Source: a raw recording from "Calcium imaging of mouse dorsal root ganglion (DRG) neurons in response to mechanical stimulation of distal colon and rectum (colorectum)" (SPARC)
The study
The authors image dorsal root ganglia (DRG, T12 to S1) ex vivo, still connected to the mouse colorectum, to find which sensory neurons respond to mechanical and chemical stimuli there and in which ganglia they lie.

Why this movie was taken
One of many recordings surveying ganglia; not chosen for its content, so it may be uneventful. T13 ganglion, saline-group mouse; sex and age not given. VGLUT2 neurons express GCaMP6f (brighter when calcium rises); widefield. Stimulus, from the file name: graded colorectal distension (steps from 15 to 60 mmHg); onset times not recorded. "Lyr2" probably means a second focal layer (unsure). Only a small share of a ganglion's neurons serve the colon. Left: fluorescence, reduced in size. Right: same field, aligned, each spot's rise over baseline relative to its surroundings (black none, white 6%), lightly smoothed; it hides field-wide changes, and focus shifts, movement or debris can light it up. Rings or crescents during shifts are probably dust. 175 frames, one in 7 of 1225, so brief events can be missed. No time stamps (complete recordings of this series last about 30 to 35 s); scale not recorded.

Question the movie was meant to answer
Do any neurons in this ganglion change calcium during colorectal distension, and if so which, when and how?

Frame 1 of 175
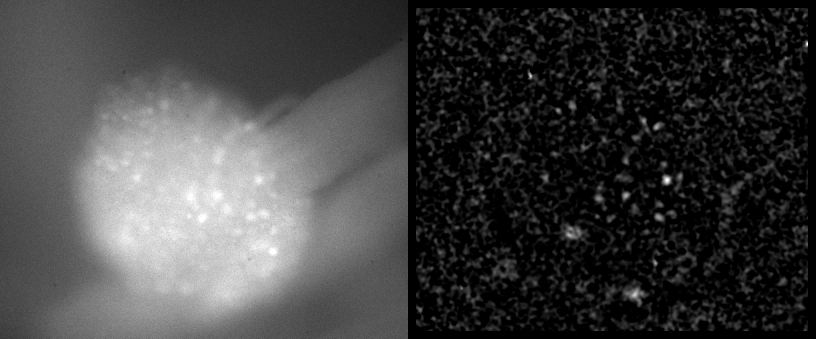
This T13 ganglion holds the cell bodies of sensory neurons whose axons run through the attached nerve trunk, with one branch to the periphery and the other to the spinal cord. The trunk leaves one flank of the rounded ganglion, and dozens of small somata stand out against a hazy glow from deeper, out-of-focus neurons. Stretch of the colon wall opens mechanically gated channels in afferent endings, and the resulting spikes travel to the ganglion. When they invade the soma, voltage-gated calcium channels open and GCaMP6f brightens. Graded distension therefore asks which of these neurons serve the colorectum and at what pressure they are recruited; most probably innervate other targets.

At the start, most neurons are at or near baseline. Bright somata in the raw view need not be active, since resting brightness also reflects GCaMP expression, resting calcium and depth. One compact, soma-sized spot toward the nerve-trunk side is clearly above its baseline, with several weaker ones nearby, so a few neurons may already have raised calcium, spontaneously or from earlier stimulation. Slight focus differences or early bleaching could also do this. Two broader, irregular patches deeper in the ganglion body may be defocused cells or movement. With onset unknown, none can yet be tied to distension.

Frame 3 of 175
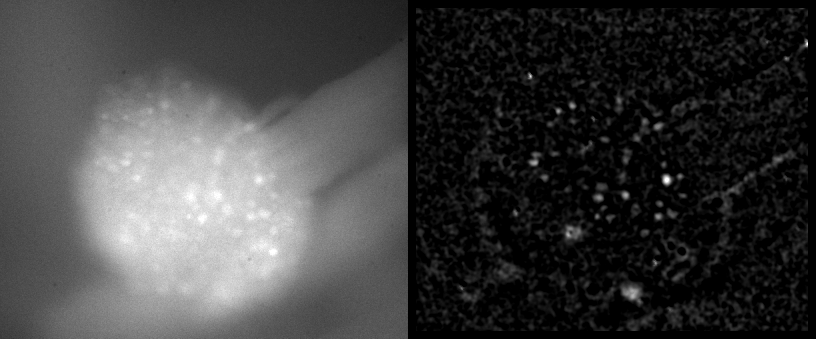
One or two neighbouring neurons on the flank opposite the nerve trunk probably fired. A compact soma there, with a fainter one beside it, gains about 4% within one sampled frame, roughly 0.2 s if this recording has the usual length, and holds that level into the current frame. In other DRG preparations of this kind a single action potential raises somatic GCaMP6f by about 3% or more, with a return to baseline over 1 to 2 s (PMC6513768), so one or a few spikes opening voltage-gated calcium channels would be enough.

Comparably bright somata nearby do not brighten with it and the ganglion has not yet been displaced, so movement is a weak explanation, although the trunk edges look clearer. The broad patch at the lower margin also brightens by nearly 2% over the same frames, so it may be a deeper, blurred neuron rather than displaced tissue. The spot near the trunk stays raised. One early rise with no known pressure could equally be spontaneous firing, so it does not yet show a colon afferent.

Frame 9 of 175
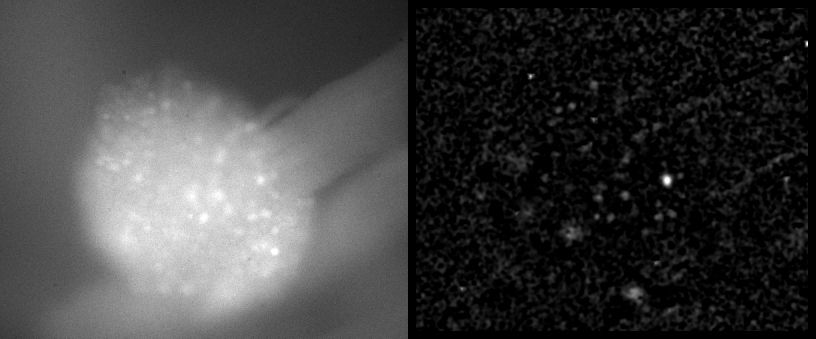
The neurons on the flank opposite the trunk have cleared their calcium. Their signal falls over several sampled frames, roughly a second if this recording has the usual length, and is in the background by the current frame. In other DRG neurons GCaMP6f returns to baseline 1 to 2 s after a spike (PMC6513768), so one or a few spikes fit. Most of the fall comes before the ganglion moves, so focus is an unlikely cause. The broad patch at the lower margin also sinks back after its early peak, as a deeper neuron's transient would.

The compact neuron near the trunk behaves differently: it stays raised, perhaps from ongoing firing. Many weaker somata around it dim together as the ganglion is displaced and refocused in the last two sampled frames, so movement explains them better than shared silencing. An L6 ganglion from another distended mouse is displaced at the same point of its recording, whereas one recorded during mucosal flow is not, so this probably marks the first pressure step. The trunk neuron was raised before it and so was not recruited by it.

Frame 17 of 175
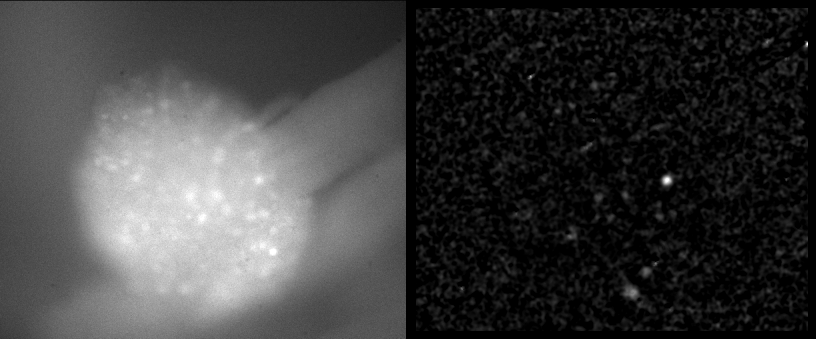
The neuron on the flank opposite the trunk fires again, about 1.6 s after its first transient if the recording has the usual length: its signal rises near frame 11 and decays within a few sampled frames. A second neuron, in the ganglion body on the side away from the trunk, brightens by one to two per cent at almost the same moment. It decays while the ganglion stays displaced, so a focus change alone does not explain it; a few spikes would. Its start soon after the probable first pressure step could be recruitment or coincidence.

The compact neuron near the trunk still holds the clearest calcium elevation, as ongoing firing or slow clearance would produce. The weaker somata around it and the broad patch in the ganglion body keep fading, which still favours refocusing or bleaching. A faint, soma-sized signal beside the broad marginal patch climbs slowly after the displacement and persists. It may be a weakly activated neuron, but the lower ganglion also comes into sharper focus, so distension has not evidently recruited a group of neurons.

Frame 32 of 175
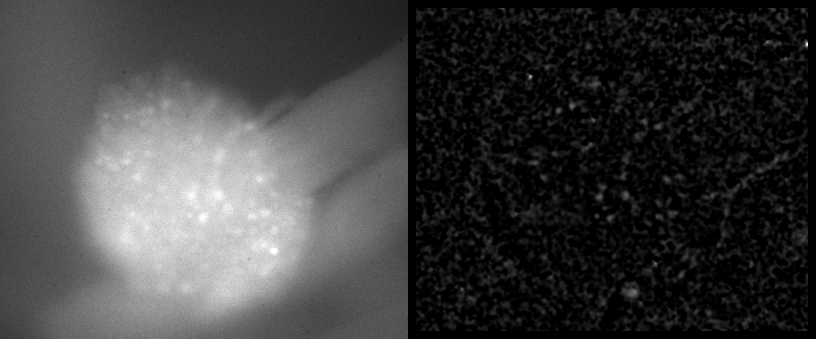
The neuron near the trunk has probably stopped firing, or slowed sharply, and is clearing its calcium. Its GCaMP6f signal holds for about another second if this recording has the usual length, loses about half its strength over roughly the next 0.6 to 1.6 s, depending on how the surroundings are allowed for, and is still slightly raised at the end. Repeated spikes that ceased would fit, with pumps and buffers restoring calcium. The decline starts while the ganglion remains displaced, so it does not mark the release of the probable first pressure step; adaptation or the end of a spontaneous train is more likely.

The neuron on the flank opposite the trunk fires twice more, near frames 19 and 28, keeping its interval of about 1.6 s. Such regular transients in one soma look like spontaneous firing. The body neuron away from the trunk also brightens again near frame 23 and decays over about a second, with no displacement at that moment. The faint marginal signal fades, and the broad patch beside it stays raised. As the stretch ends the ganglion swings back, which probably marks pressure release.

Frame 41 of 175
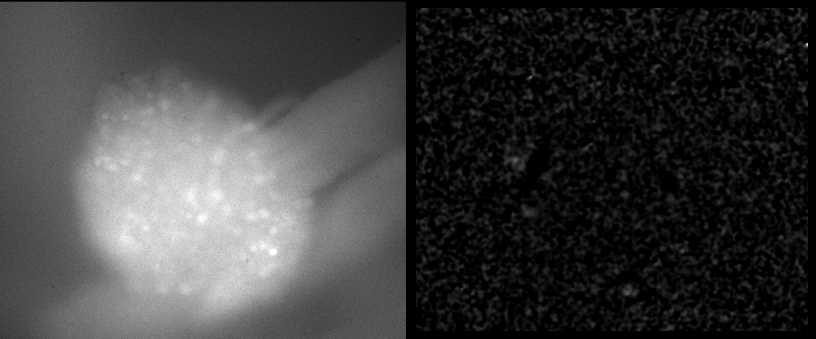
Three neurons fire separately while the ganglion rests between two displacements. The body neuron away from the trunk brightens near frame 35, for at least the third time, at intervals of about 2.4 s if this recording has the usual length. The neuron on the flank opposite the trunk keeps its shorter rhythm with a transient at frame 36. A third soma, between the centre and the trunk neuron, gains about 2% within one sampled frame near frame 37 and decays over about 0.8 s. A fast rise and slower decay in one soma are what one or a few spikes produce.

Many other small somata brighten together with the trunk edge as the tissue swings back and dim together when it is displaced again near frame 40, so for these movement is likelier than shared firing. The new displacement is larger than the first and comes at the same point in a second recording of this ganglion, so it probably marks the second pressure step. The three neurons fired before it, which points to spontaneous activity. The trunk neuron's calcium keeps falling.

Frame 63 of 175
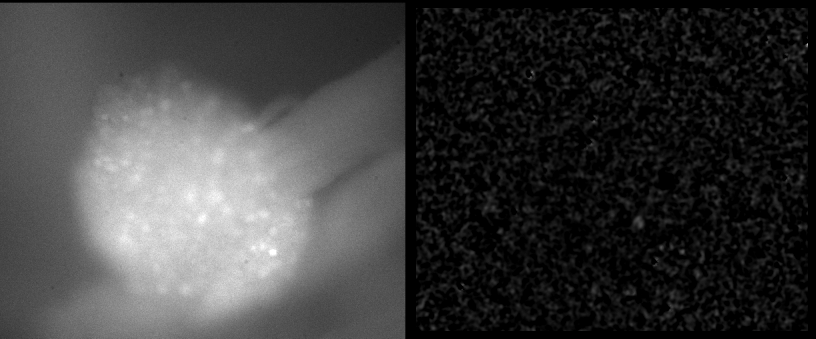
The body neuron away from the trunk has another clear calcium rise, its strongest so far: it climbs within about 0.4 s to a compact peak near frame 47, then decays over a few seconds if the recording has the usual length. It follows its earlier transients by about 2.3 s, close to their own spacing, so it looks like continued slow firing. The diffuse patch that appears before and after this peak lies over the flank neuron and returns about every 1.6 s, near frames 44, 52 and 60, so it is that cell's regular firing rather than a focus effect.

The soma between the centre and the trunk neuron brightens sharply in the current frame, where it also flashed near frame 37. No other group of neurons rises, although the ganglion stays displaced for almost the whole stretch, about 5 s, as a held second pressure step would produce. Neither rhythm visibly changes during the probable step, so spontaneous firing fits better than recruitment by distension.

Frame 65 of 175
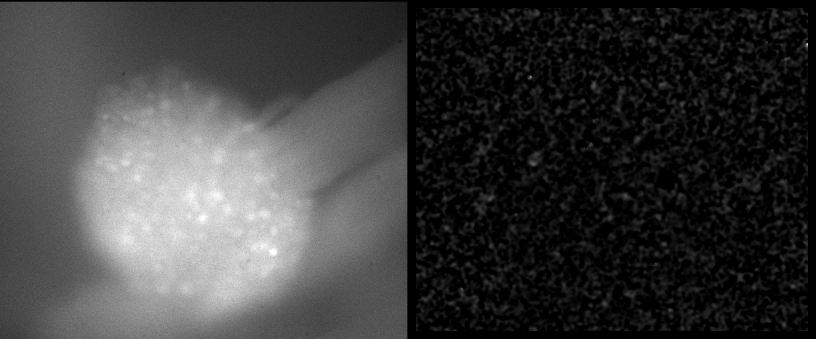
The neuron on the flank opposite the nerve trunk brightens again, as its signal emerges from background within one sampled frame, about 0.2 s if this recording has the usual length. It is the same site that has fired regularly since the start, so another one or few spikes opening voltage-gated calcium channels in the soma is the likely cause. The ganglion begins to swing back at the same moment, probably because the second pressure step is released, so refocusing may add to this rise.

The more central signal persists for one more sampled frame and is then nearly gone. Its site also flashed near frame 37 with the same one-frame rise and short decay, so it is more likely a sparsely firing neuron than a focus flicker. Neither cell started firing with the probable pressure step, so neither can be called a colon afferent.

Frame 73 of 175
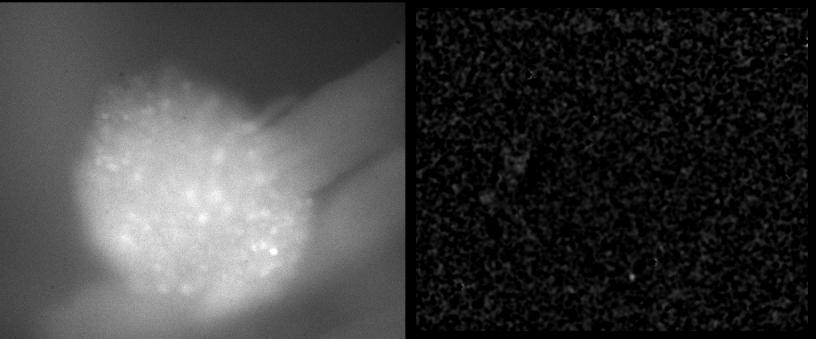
A compact neuron in the ganglion's lower part begins to raise its calcium. Its signal starts just after the tissue swings back near frame 65, becomes distinct near frame 69 and keeps rising while the other somata fade. Debris is unlikely, because a small cell brightens at that place in the fluorescence itself. It starts in the pause between two displacements, so the onset does not match the start of a pressure step; a delayed response to the previous step or spontaneous firing is possible.

The flank neuron opposite the trunk fades quickly and brightens again near frame 69, still consistent with firing but overlapping a shared change. Many small somata and the trunk edge brighten together while the ganglion is back in its resting position and dim together at the end, so focus is likelier than shared spiking for these. In the current frame the ganglion is displaced once more, at the same point as in a second recording of this ganglion and in a distended L6 ganglion, which probably marks the third pressure step. The irregular patches and dark zones on the far flank fit displaced tissue.

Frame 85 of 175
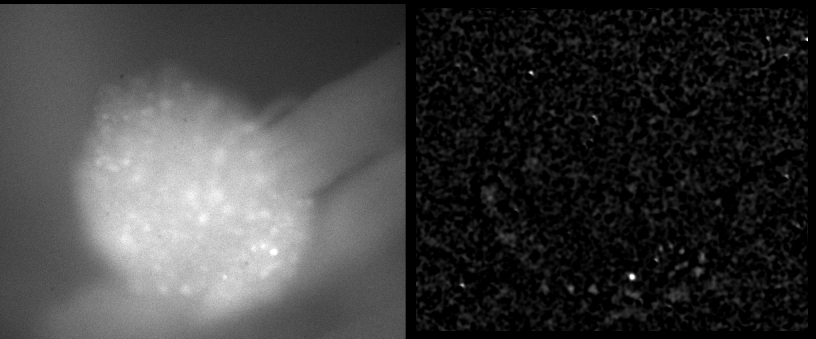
The neuron in the ganglion's lower part now carries a sustained calcium rise, the clearest so far. Its signal climbs over about the first second if this recording has the usual length, then stays strong to the end of the stretch, while a small bright cell becomes visible at the same place in the raw view. A single short burst should have begun to decay, so repeated spikes probably keep its voltage-gated calcium channels opening. The display may saturate here, so the plateau could hide further change.

A cluster of small somata toward the trunk and a row at the lower margin appear together with sharp spots outside the ganglion, probably dust, as the tissue is displaced, so movement explains them better than shared firing. The lower neuron started before that displacement and rises far more. If the displacement marks the third pressure step, stretch could at most have strengthened a rise already under way. The sparsely firing soma near the centre flashes once near frame 75 and the flank neuron keeps firing, neither clearly changed by the step.

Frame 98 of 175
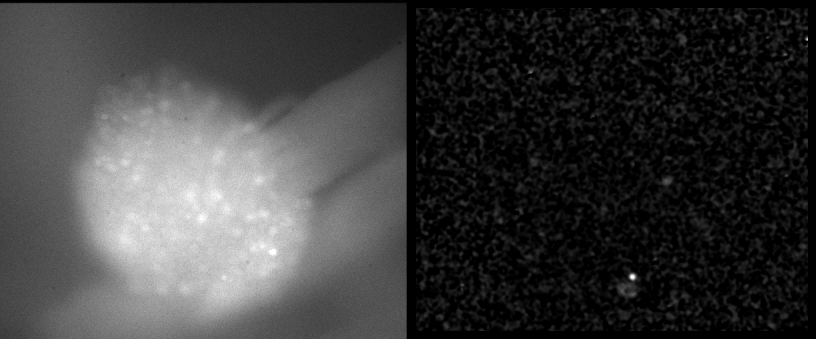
The neuron in the ganglion's lower part keeps its calcium high for about another 2.5 s if this recording has the usual length, with at most a slight weakening. GCaMP6f should have decayed clearly after one short burst, so repeated spiking probably continues, although slow clearance could contribute. Near frame 97 the tissue swings back and the displaced somata and sharp spots fade together, yet this neuron stays bright. That supports a real calcium rise. It also means that its firing does not stop when the third pressure step is probably released.

The neuron near the trunk begins a second slow calcium rise. It climbs from about frame 88, while the ganglion is still displaced and its upper part out of best focus, and is a distinct patch by the current frame. Because focus was unfavourable, its start is probably real. The body neuron away from the trunk has another brief transient near frame 88. A broader signal beside the lower neuron also grows slowly; it lies where the broad marginal patch was at the start and may be the same deeper neuron.

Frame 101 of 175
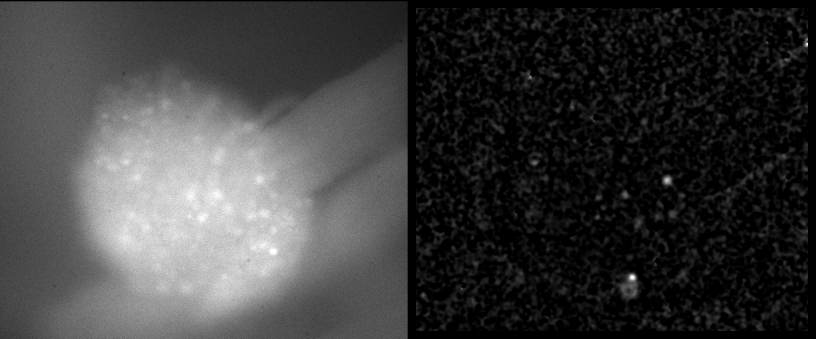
The neuron near the trunk is raising its calcium again, at the same site that was raised at the start. Its signal strengthens step by step over about half a second if the recording has the usual length, as repeated spikes would produce if calcium entered faster than it was cleared. The ganglion is back in its resting position, which sharpens the trunk edge and several weak somata nearby and probably adds to this rise, but the climb began before the tissue moved and exceeds theirs.

The lower neuron stays strongly raised, consistent with continued firing, and the broad signal beside it strengthens and looks ring-like. A larger soma could look this way because GCaMP6f is largely kept out of the nucleus, but defocus or dust could also make a ring. The sparsely firing soma near the centre flashes in the current frame, and the body and flank neurons brighten too. All this activity falls in the probable pause between pressure steps, so it argues against simple recruitment by distension.

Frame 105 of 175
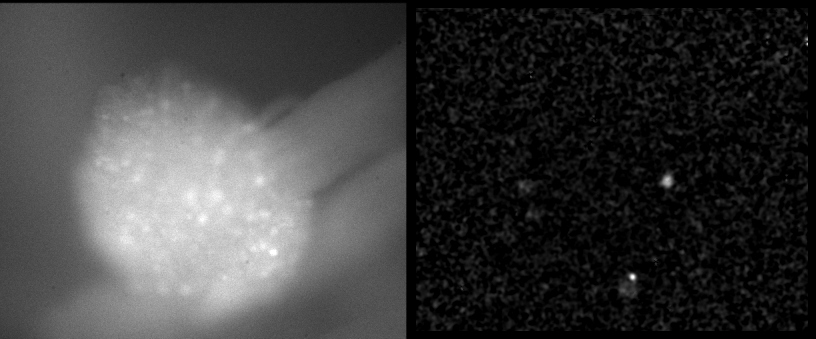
The neuron near the trunk carries its own calcium rise. Its signal strengthens for another two or three sampled frames, about half a second if the recording has the usual length, as repeated spikes would produce if calcium entered faster than it was cleared. By the current frame the weak somata around it and the trunk edge have faded into the background, yet this neuron remains clearly raised. It is also dimmer and broader now, which fits slight defocus as the tissue starts to shift at least as well as the start of decay.

The lower neuron still holds its calcium high, consistent with continued firing. The broad signal beside it weakens slightly and loses its ring-like outline, so its identity as a third active neuron remains doubtful. A faint, soma-sized signal also emerges in the body toward the opposite flank. The flash of the soma near the centre has decayed within about 0.6 s, as after one or a few spikes. Two neurons are thus active together for seconds, with staggered onsets. Neither onset matches the start of a displacement, so different pressure thresholds are a poor explanation and independent spontaneous trains fit better.

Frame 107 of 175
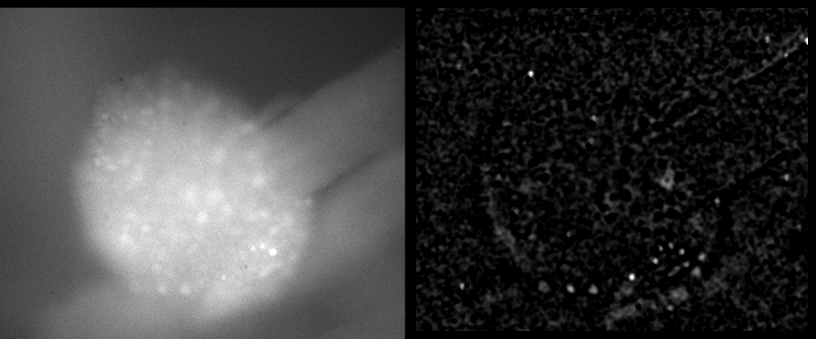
The ganglion is pulled sharply, rather than many neurons firing at once. This is the fourth and largest displacement: each has been bigger than the last, and they come at the same points in a second recording of this ganglion and in a distended L6 ganglion from another mouse, but not in a ganglion recorded during mucosal flow. The published protocol for this preparation uses steps of 15, 30, 45 and 60 mmHg, each held for 5 s (PMC6513768), so this is probably the onset of the highest pressure, transmitted mechanically through the attached tissue.

Within one or two sampled frames the cluster of small somata toward the trunk reappears with a row of somata at the lower margin and sharp spots outside the ganglion. The lower somata sharpen while central ones blur, as a change in focal plane would produce. The neuron in the lower ganglion stays bright throughout, again supporting a genuine sustained calcium rise. The neuron near the trunk becomes dimmer and ring-like as its surroundings blur, so defocus explains its drop better than calcium clearance. No additional neuron is convincingly recruited at once.

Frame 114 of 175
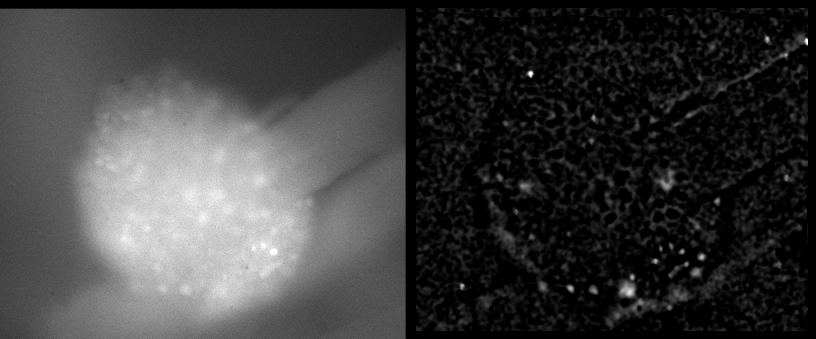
The broad signal beside the lower neuron now behaves like a separate neuron raising its calcium. It climbs stepwise to a bright, soma-sized signal over about 1.2 s if the recording has the usual length. Meanwhile the displaced cluster, the row of marginal somata and the sharp spots outside the ganglion stay nearly constant, so a new focus shift is unlikely. Repeated spikes adding calcium would fit, and its blurred outline suggests a deeper or larger soma. It rises soon after the probable onset of the highest pressure, which makes it the best candidate so far for a distension response. However, it was already weakly raised before, and one rise could be coincidence.

The compact lower neuron fades over the same period although the ganglion stays displaced, probably because firing slowed or stopped and calcium was cleared. Its brightening neighbour may exaggerate the drop. The neuron near the trunk stays weakly raised and blurred. A faint signal in the body toward the opposite flank roughly doubles and may be a second neuron active during this step, although it had begun to emerge before the displacement.

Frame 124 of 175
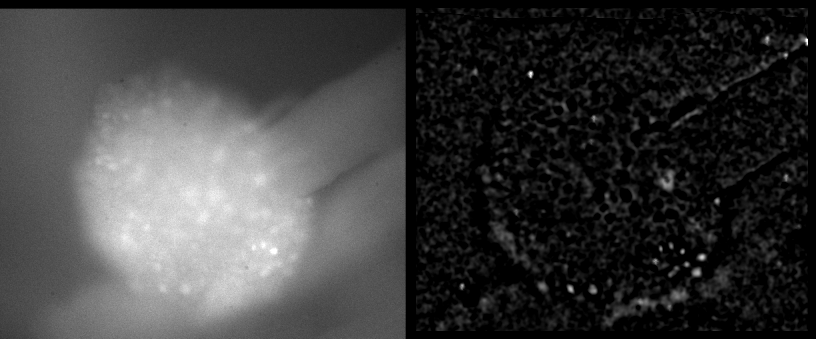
The broad, probably deeper neuron at the lower margin has stopped firing, or slowed sharply, and is clearing its calcium. Its GCaMP6f signal starts to drop almost at once, falls to roughly half within about 0.8 s if the recording has the usual length, and is almost lost in the background by the current frame, a course that fits pumps and buffers removing calcium once spikes no longer supply it. The ganglion stays displaced and the marginal somata, the cluster toward the trunk and the sharp spots barely change. A focus shift is therefore unlikely, and the highest pressure is probably still applied. If the neuron responded to it, it adapted within about 2 s; mesenteric afferents, which reach the cord by the splanchnic nerve, often adapt rapidly and respond only at noxious distension (PMC6288476). A spontaneous train that ended would look the same.

The faint signal in the body toward the opposite flank also fades, more slowly. The compact neuron beside the broad one loses its last trace. The sparsely firing soma near the centre flashes once near frame 118, and the neuron near the trunk stays blurred and weakly raised.

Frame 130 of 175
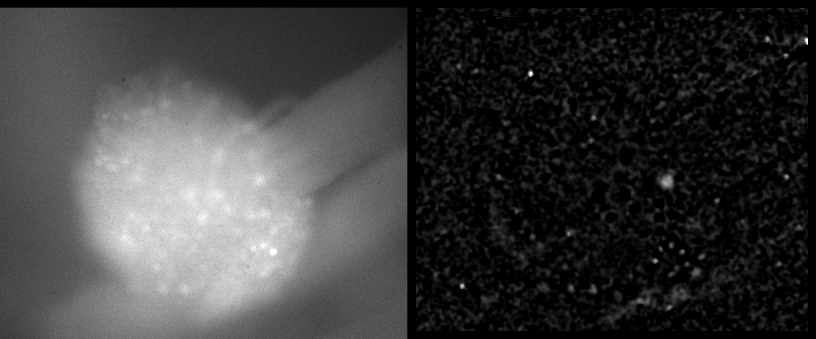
The neuron near the trunk probably kept its calcium raised throughout the period when it was blurred, which makes the earlier doubt about whether it was still active less warranted. For about a second, if the recording has the usual length, its signal stays crescent-shaped. Within the last one or two sampled frames the cluster of small somata toward the trunk, the marginal row and the trunk edge fade together as the tissue swings back, probably because the highest pressure is released after about 5 s. The neuron moves the opposite way, becoming compact and brighter.

That sharpening reflects refocusing rather than a new burst. Still raised about 6 s after it became distinct, the cell probably keeps firing. The two lower neurons do not reappear with the return, supporting the view that they had cleared their calcium. The sparsely firing soma near the centre has another one-frame rise near frame 126 and decays before the tissue moves, so its flashes are not caused by displacement. Because the trunk neuron's activity began before this pressure step, its persistence does not by itself show a slowly adapting distension response.

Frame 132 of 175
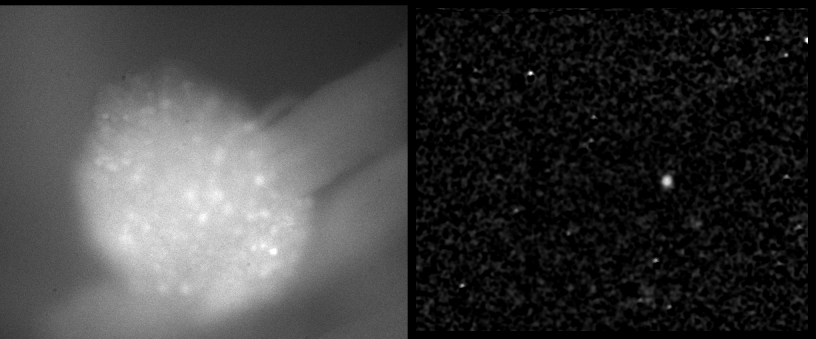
The neuron near the trunk almost certainly holds a real calcium elevation, now the only convincing sustained one in the ganglion. Over two sampled frames, about 0.4 s if the recording has the usual length, the last of the small-soma cluster and the diffuse signal along the lower margin sink to near background as the tissue settles back. This neuron becomes rounder and somewhat brighter instead. Incomplete return of focus is now less likely, because its neighbours have returned to baseline and it has not.

The brightening coincides with refocusing, so it need not mean faster firing. Continued spiking probably keeps calcium entry balanced against clearance, although slow clearance could contribute. The two lower neurons stay silent, and only very faint patches remain near the margin. The return of the tissue probably marks the release of the last pressure step, and the neuron does not fall silent with it. A colon afferent driven by held distension should slow on release, so spontaneous firing, possibly of a neuron with another target, fits better, although an after-discharge is possible.

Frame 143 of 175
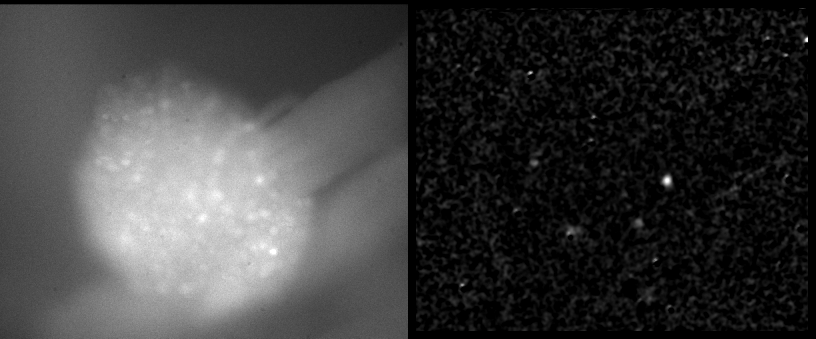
The neuron near the trunk keeps its calcium high for about another 2 s if the recording has the usual length, with no clear decay. It has now been raised for at least 8 s, well beyond the decay of one short burst, and it holds while the tissue is fairly still and pressure has probably been released. Sustained firing remains the best explanation, with slow calcium clearance a possible contributor.

Two other neurons fire briefly and separately. The soma between the centre and the trunk neuron gains 3 to 4% in one sampled frame near frame 133, decays over about 0.8 s, and brightens again in the current frame. The neuron on the flank opposite the trunk brightens near frames 135 and 143, about 1.6 s apart, the interval it kept at the start. These are the shapes that one or a few spikes produce, so a focus change is an unlikely cause. A third signal, in the lower central body, emerges with them at the site of the broad patch seen in the opening frames. It lies beside a fixed speck, so its course must be seen before it counts as a neuron.

